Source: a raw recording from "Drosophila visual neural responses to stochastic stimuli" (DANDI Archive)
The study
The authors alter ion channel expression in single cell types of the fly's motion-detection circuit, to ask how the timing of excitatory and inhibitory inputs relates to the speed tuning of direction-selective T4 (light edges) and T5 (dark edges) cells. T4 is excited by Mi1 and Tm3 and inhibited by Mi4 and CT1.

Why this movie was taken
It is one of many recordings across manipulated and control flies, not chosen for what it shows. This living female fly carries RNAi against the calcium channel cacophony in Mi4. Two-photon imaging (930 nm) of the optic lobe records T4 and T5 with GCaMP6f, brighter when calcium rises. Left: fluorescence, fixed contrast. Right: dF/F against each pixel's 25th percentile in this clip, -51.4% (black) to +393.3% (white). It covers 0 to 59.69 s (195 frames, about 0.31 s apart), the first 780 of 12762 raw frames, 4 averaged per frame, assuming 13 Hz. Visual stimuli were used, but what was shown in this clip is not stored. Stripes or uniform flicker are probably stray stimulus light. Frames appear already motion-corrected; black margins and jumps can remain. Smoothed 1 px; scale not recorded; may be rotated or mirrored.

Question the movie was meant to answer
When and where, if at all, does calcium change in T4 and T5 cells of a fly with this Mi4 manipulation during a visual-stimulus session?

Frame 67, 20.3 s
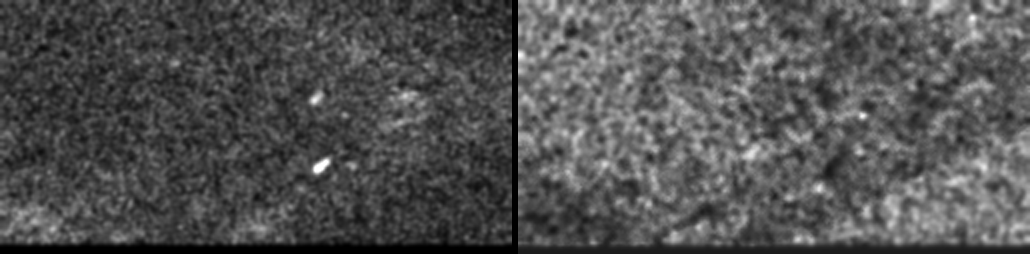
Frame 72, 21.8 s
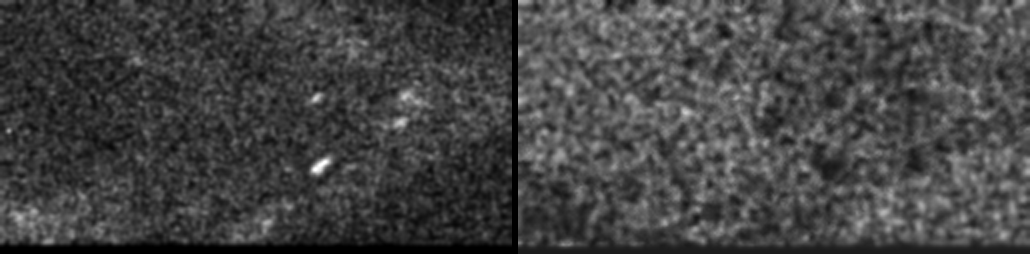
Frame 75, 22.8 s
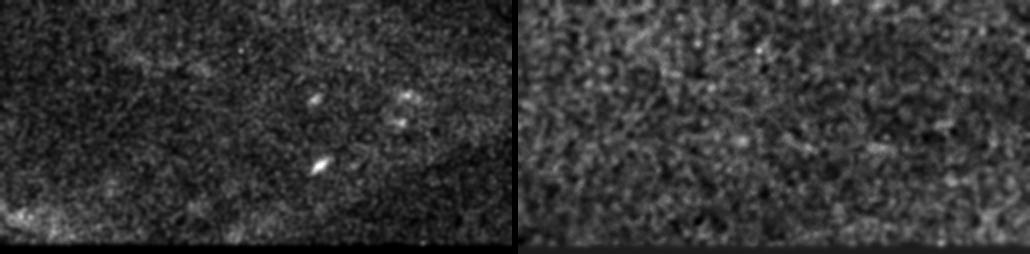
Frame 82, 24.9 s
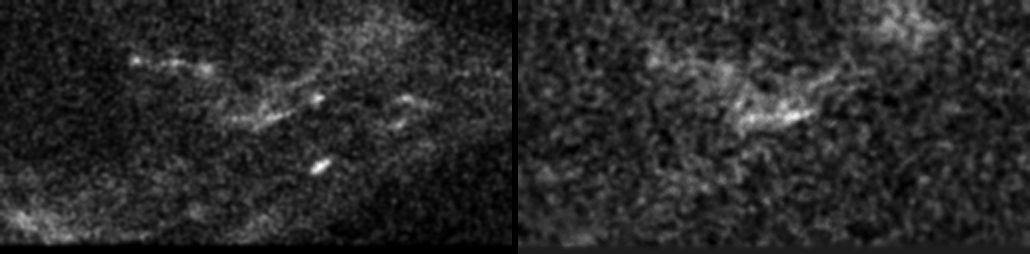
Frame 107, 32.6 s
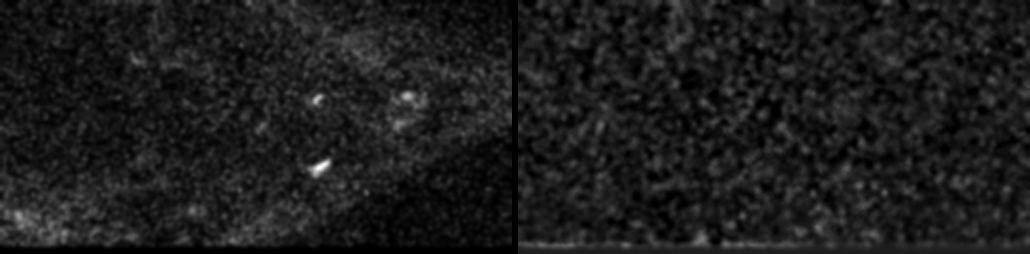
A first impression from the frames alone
One pair of deep foci responds to opposite sweep directions, and probably to both light polarities. Frames: the two foci come last in the inward sweep (peak 13.5 s, light rising), join the strand active at 24.9 s (inward, light falling), and come first in the outward sweep (33.2 to 33.8 s, light rising). The foci sit at the same place at 13.5 and 33.8 s; at 24.9 s the overlap is good but the active strand is longer. Knowledge: T4 and T5 axon terminals prefer one motion direction and one edge polarity, while T4 dendrites of all four subtypes intermingle in medulla layer M10. Inference: the foci may be mixed processes of several cells. Alternatively, single processes may have lost null-direction suppression, which weaker Mi4 inhibition could cause in T4. The second reading would bear directly on the manipulation, but one fly cannot support it.

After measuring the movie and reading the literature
Two bright spots answer light from both directions
In one fly with weakened Mi4 neurons, two tiny spots in the motion-vision circuit brightened when a light edge swept either way but when a dark edge swept only one way; each sweep was seen once, two-way spots also occur in unmanipulated controls, and a blend of several cells is the likelier though untested reason.

T4 cells answer moving light edges, T5 moving dark edges, each largely in one direction. In this Mi4-knockdown fly, two of two compact foci depart from that. What could not be tested comes first: there is one sweep of each kind, no stimulus record, no vertical sweep, no subtype label, an unidentified neuropil, and a source paper I could not open. Cause and mechanism are therefore untested.

Seen: focus A rises by 338, 145 and 380 in the first light, first dark and second light sweeps, and by at most 33 in the second dark sweep. Focus B gives 318, 134, 309 and at most 45. Bright reference spots do not follow. Clipping hides the exact light ratio, but an outer ring still shows both sweeps. The dark pattern matches the light pattern as well as noise allows, which removes the reader's refuting condition. But the match is not exact: registered light responses are offset by 0.7 px at A and 1.3 px at B, in different directions, and the dark ones by up to 1.8 px. That hints at neighbouring processes, though residual motion could add to it.

Opposite sweep directions are inferred from mirrored stray-light curves. The reversed peak order in this fly (6 sites, rho -0.95) includes the foci and cannot be retested without them. The Mi1-driver control shows the same reversal at 16 sites (rho -0.82).

Interpretation: a spot answering both polarities is probably not one cell. Dense overlap of T4 dendrites is a known hazard in calcium imaging, and smoothing and optical blur could merge neighbours. I put pooled processes, or off-axis T4 overlapped by T5, at about 72%.

Against an ordinary reading, the full pattern is rare elsewhere: 2 of 136 light sites. The control's two-way sites mostly lack dark responses and lie on fibres, perhaps a different structure. A non-directional local ON response (12%) also cannot be excluded.

Lost null suppression through Mi4 fits the circuit, and blocking C3 raises T4 null responses. It is weakened here: two-way light sites number 5 of 51 in the two testable Mi4 flies and 12 of 62 in the two controls, and two-way dark sites appear in this fly and both controls. Planes are unmatched, so this is no genotype comparison; it shows only that two-way light sites need no Mi4 manipulation. I give it about 6 to 8%.

The claim stays at two foci in one fly. Sparse or subtype-specific labelling with repeated four-direction edges, in matched planes of control and Mi4 flies, would decide.

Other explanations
1. Lost null-direction suppression in T4 from weaker Mi4 inhibition (about 8%). For: Mi4 sits on T4's null side (PMC7069908); two-way light with one-way dark at A and B (2 of 2). Against: 5 of 9 light sites in this fly are one-way; the second Mi4 fly has 2 of 42; pooled, the two testable Mi4 flies have 5 of 51 and the two controls 12 of 62; two-way dark sites, which a T4-only defect does not predict, also occur here (2 of 12) and in the Slo control (4 of 20) and Mi1 control (6 of 24). Not tested: matched planes, tuning of single labelled cells.

2. Non-directional ON response to local brightening (about 12%). For: one passage per sweep would give the same reversed order, and responses last only 2-4 frames above half maximum. Against: D1 also raises the foci, so it would need added T5 signal. Cannot be tested without flashes.

3. D2 absence is trial variability (not exclusive). One sweep only; cannot be tested in this clip.

4. Motion, focus or stray-light artefact (about 3%). Against: reference spots do not follow; null windows over 5 SD 0 of 36; patterns differ between sweeps.

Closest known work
Nearest: PMC13096777 (passages opened). About 30 T4 dendrites overlap per column, and overlap of subtypes could not always be excluded in calcium imaging. Same: mixed-subtype signals are expected in T4 recordings. Differs: restricted to T4b/c, gratings. Left as new: only one more instance, 2 foci in 1 fly, with two-way light and one-way dark responses.

PMC13211874 (passages opened): blocking C3 raises T4 null-direction responses, C2 those far from the preferred direction. Differs: C2/C3 rather than Mi4, averages of axon terminals over flies.

PMC7069908 (passages opened): review of polarity and direction selectivity; Mi4 and CT1 on T4's null side.

PMC5582866 (passages opened): null suppression in all T4 and T5 subtypes, normal flies.

PMC5047565 (passages opened): lobula plate regions answering several directions (diagonal and cardinal). Differs: gratings, not opposite edges.

PMC8769539 (passages opened): T4/T5 terminals with six subtypes. PMC6797552 (passages opened): T4 fibres bundled from several columns; anatomy. PMC4664581: tried, unavailable.

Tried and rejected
The reader's refuting condition, that the 24.9 s signal lies beside the foci: not met at A and B (correlations 0.71 and 0.73, dip to about 32 between them), though D1 is offset 1.2 to 1.8 px and at a third spot G (x128, y63) by 3-4 px.

A looser count required no low index and a broad background; it gave 37 of 56 two-way sites in the second Mi4 fly and 44 of 59 in the Mi1 control. High-pass filtering cut these to 13 of 42 and 16 of 37, and to 2 and 12 with index under 0.33; the strict count is used. It holds for detection at 6, 8 or 10 SD: this fly 3 of 18, 9, 7; Mi1 control 14 of 53, 12 of 37, 10 of 29.

Null windows in other movies exceed 5 SD at a rate up to 0.055, and some listed sites look like shoulders or drift. No genotype statistics: one to two usable flies each.

Processing: the movie is a single plane, not a projection. Averaging 4 raw frames and 1 px smoothing cannot create transients timed to sweeps but could merge neighbouring processes into one two-way spot. Clipping makes the light responses look more equal. The excerpt, 780 of 12762 raw frames, leaves one sweep of each kind.

